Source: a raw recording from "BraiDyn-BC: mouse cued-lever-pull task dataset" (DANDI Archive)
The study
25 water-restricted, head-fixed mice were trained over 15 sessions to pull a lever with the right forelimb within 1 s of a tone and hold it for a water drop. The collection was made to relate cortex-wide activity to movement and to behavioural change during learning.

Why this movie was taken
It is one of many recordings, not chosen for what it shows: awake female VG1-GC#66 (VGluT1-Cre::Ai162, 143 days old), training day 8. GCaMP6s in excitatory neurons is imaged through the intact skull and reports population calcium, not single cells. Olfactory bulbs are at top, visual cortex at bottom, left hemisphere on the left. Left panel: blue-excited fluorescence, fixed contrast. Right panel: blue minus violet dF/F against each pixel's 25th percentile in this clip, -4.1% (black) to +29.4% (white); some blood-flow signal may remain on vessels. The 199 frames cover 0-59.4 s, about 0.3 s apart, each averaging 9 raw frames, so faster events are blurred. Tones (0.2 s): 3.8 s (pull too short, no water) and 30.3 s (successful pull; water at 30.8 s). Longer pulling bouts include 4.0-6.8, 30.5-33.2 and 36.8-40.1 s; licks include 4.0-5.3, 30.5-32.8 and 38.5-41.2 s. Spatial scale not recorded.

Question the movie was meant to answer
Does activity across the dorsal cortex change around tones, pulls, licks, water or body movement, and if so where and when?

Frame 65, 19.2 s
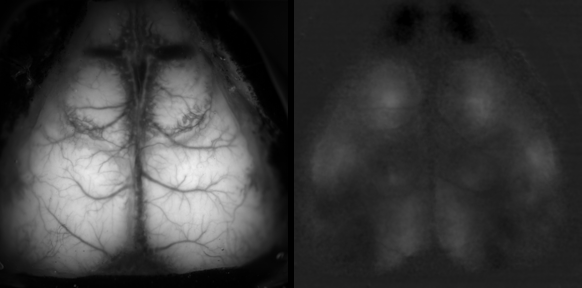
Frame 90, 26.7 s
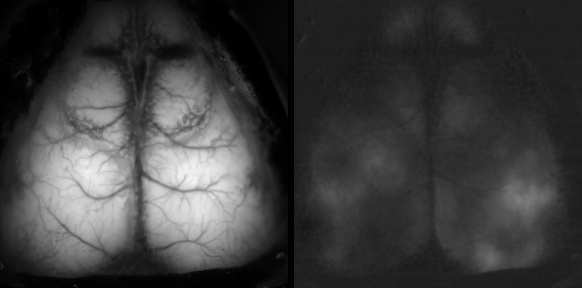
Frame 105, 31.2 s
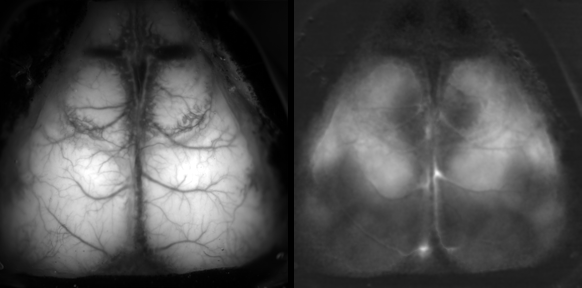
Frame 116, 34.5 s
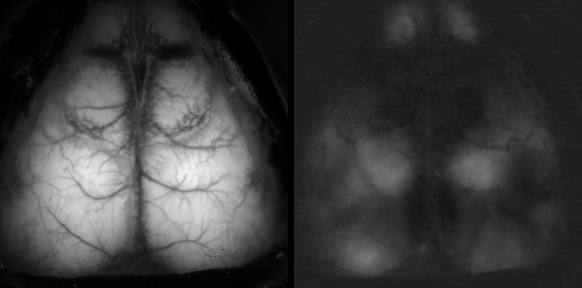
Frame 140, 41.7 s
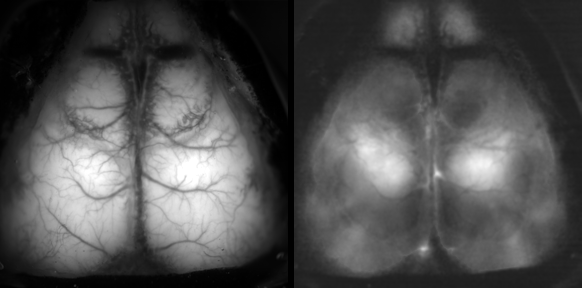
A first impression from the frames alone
The bulbs are darkest in the midline or frontal state that precedes action, not simply when cortex is quiet. Frames: the bulbs fall visibly below background at 18.6-19.2, 28.8-30.3, 49.2 and 54.3 s, when retrosplenial or frontal cortex is raised and the central patches are low. Each dark period is followed within about 1.5 s by a pull. In the sheet-wide low at 23.7 s and the posterior trough at 45.6 s the bulbs remain visible. The notes treated the bulbs mainly as trailing somatosensory cortex. Inference: a slowed or held breath, or reduced sniffing, before a self-started or expected action could lower mitral and tufted cell activity. Bulb decay after the last movement could give the same timing.

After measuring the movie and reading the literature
Smell centres dim when body cortex goes quiet
The olfactory bulbs go dark when body-sensing cortex is quiet (31 of 33 dark periods in six one-minute recordings of four mice), with midline cortex also raised mainly during the task, and there is no consistent evidence that the darkness signals a coming lever pull.

Not tested: breathing was not available, so the proposed held breath has no direct evidence here.

Seen. The bulbs sink well below their resting level in four periods of this clip, all with the central (probable hindlimb) patches low and three with midline cortex above its median. The dips are bilateral, present in raw blue fluorescence and far beyond off-brain noise; display clipping understates them. Averaging nine frames hides single sniffs but cannot create multi-second dips.

Counted across six clips from four mice, low somatosensory cortex accompanies 31 of 33 dark periods. Raised midline with low somatosensory cortex accompanies 12 of 19 in task clips (3.4 expected) but 1 of 14 in rest clips (1.3 expected). So the first reader's pattern repeats in the task, yet a raised midline is not needed for dark bulbs.

The bulbs trail somatosensory cortex in five of six clips (six of six in raw blue). In this clip the apparent opposition to midline cortex (about -0.33) disappears once 4 s of somatosensory history are included (-0.10 and -0.04), and adding midline improves held-out prediction in one of six clips, by 0.02. I therefore favour lagged following of somatosensory and movement-related activity, at about 60%.

Against this: the models leave the troughs too dark and fail to predict the bright bulbs at 24.0 and 45.6 s; time since the last pull alone predicts little; one mouse is fitted poorly; the day-7 clip keeps a weak retrosplenial link. The refutation set by the first reader, full prediction by history, was not met.

Action. All four dark periods precede a pull, against 2.45 by chance (p 0.13). Over all clips it is 16 of 33, against 14.9. Stricter or equal thresholds stay null; the loosest gives 34 of 58 against 26.9 (p 0.02). A pre-pull shortfall beyond history and pull timing appears in this mouse's task clip (p 0.07) and rest clip (p 0.01), but not in its day-7 clip or the other three mice. The task itself demands at least 3 s without pulling before a tone, which builds stillness into cued pulls.

Mechanism, inferred: slower sniffing at rest is plausible, since mitral and tufted cells follow inhalation speed without odour (PMC6306510), although putative mitral cells change in the opposite direction. The nearest paper, the source, already says pull-aligned bulb activity follows pupil dilation. What is left as new is the task-only coincidence with raised midline, from few periods and uncorrected tests. Respiration or nose motion across all sessions would decide.

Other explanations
1. Task-state midline/frontal activity with bulb suppression: about 20%. For: HL low plus midline high in 12/19 task dark periods (3.4 expected) against 1/14 at rest (1.3 expected); same sign in 4/4 task clips, opposite in 2/2 rest clips. Against: almost no extra held-out prediction (1/6 clips), and low HL alone accompanies 31/33.

2. Slowed or held breath in preparation for a pull: about 8%. For: pre-pull shortfall beyond history and timing in two clips of one mouse (-0.42%, p 0.07; -1.57%, p 0.01); with looser thresholds dark periods precede pulls above chance (lowest 25%: 34/58 against 26.9, p 0.02; lowest 20%: 26/47 against 21.5, p 0.09). Against: lowest 15% and 10% give nothing (19/38 against 17.3; 13/25 against 11.6), though preparation should show in the deepest dips; no shortfall in this mouse's day-7 clip or consistently in the other three mice; one of four main dips precedes a randomly timed tone.

3. Stillness slows sniffing, without planning. This is a mechanism within the best explanation, about 50% and untested. For: OB against body movement rho 0.54 main, 0.12-0.84 elsewhere. Against: weak in GC#73 (0.12); mitral cells are reported to be inhibited, not excited, by fast sniffs.

4. Blood flow, motion, averaging or display: about 7%. Present in raw blue, bilateral, control flat. The violet channel could not be seen alone.

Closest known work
Nearest: PMC12307678 (opened, passages), the same dataset: OB pull-aligned time course follows pupil, together with RSPagl. Left as new: only that dark bulbs accompany low somatosensory activity (31/33), trail it, and coincide with raised midline in task but not rest clips (12/19 against 1/14). The paper groups OB with RSPagl on trial average; here the instantaneous OB-RSP correlation is 0.04 in the main clip.

PMC6306510 (opened, passages): without odour, mitral/tufted activity changes with inhalation speed; putative tufted cells excited and putative mitral cells inhibited by faster sniffs. Supports sniff dependence; mitral sign opposes simple dimming. No cortex or lever task.

PMC6893036 (opened, passages): locomotion raises respiratory rate and oxygenation, including in bulb. Oxygen, not calcium.

PMC9671502 (opened, passages): wide-field activity decodes self-initiated pulls; limb cortex most informative; quiescence treated as a confound. Text search found no OB result.

PMC7378796 (opened, passages): sniff-locking of bulb neurons and brain state.

Not opened (abstract openings/titles only): PMC3610170 (awake bulb calcium predicted by sniff timing); PMC9298976 (stimulated sniffing precedes locomotion, roughly opposite direction); PMC7005287 and PMC13561358 (human breathing and readiness potential; the second attributes the link to shared coupling to movement onset).

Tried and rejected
- Artefact: raw blue, left/right, off-brain control, clipping; OB lag repeated in raw blue. Nine-frame averaging (0.3 s) hides single sniffs and makes lags coarse (1-3 samples), but cannot create multi-second dips. The 25th-percentile baseline makes some negative values inevitable. One minute per clip is a small excerpt. The RSP box lies near midline vessels, so some residual blood-flow signal there is possible.
- Controls at the same time since last pull: few matches, mixed sign (z +0.87, -0.18, -0.89, -0.14, +1.01, +0.93).
- Raw pre-pull OB (gaps of at least 1.5 s): low in main, rest #66 and GC#117 (p 0.01-0.03), not in three others. After HL history by cross-validated model: main -1.10 (p 0.01), rest #66 -1.88 (p 0.01), GC#117 -0.59 (p 0.20). With pull timing added: -0.42 (p 0.07), -1.57 (p 0.01), +0.89 (p 0.93).
- Dark-to-pull counts: null at the strictest thresholds, positive at 25%.
- P values are circular shifts within one minute (smallest 1/199), uncorrected for many tests.

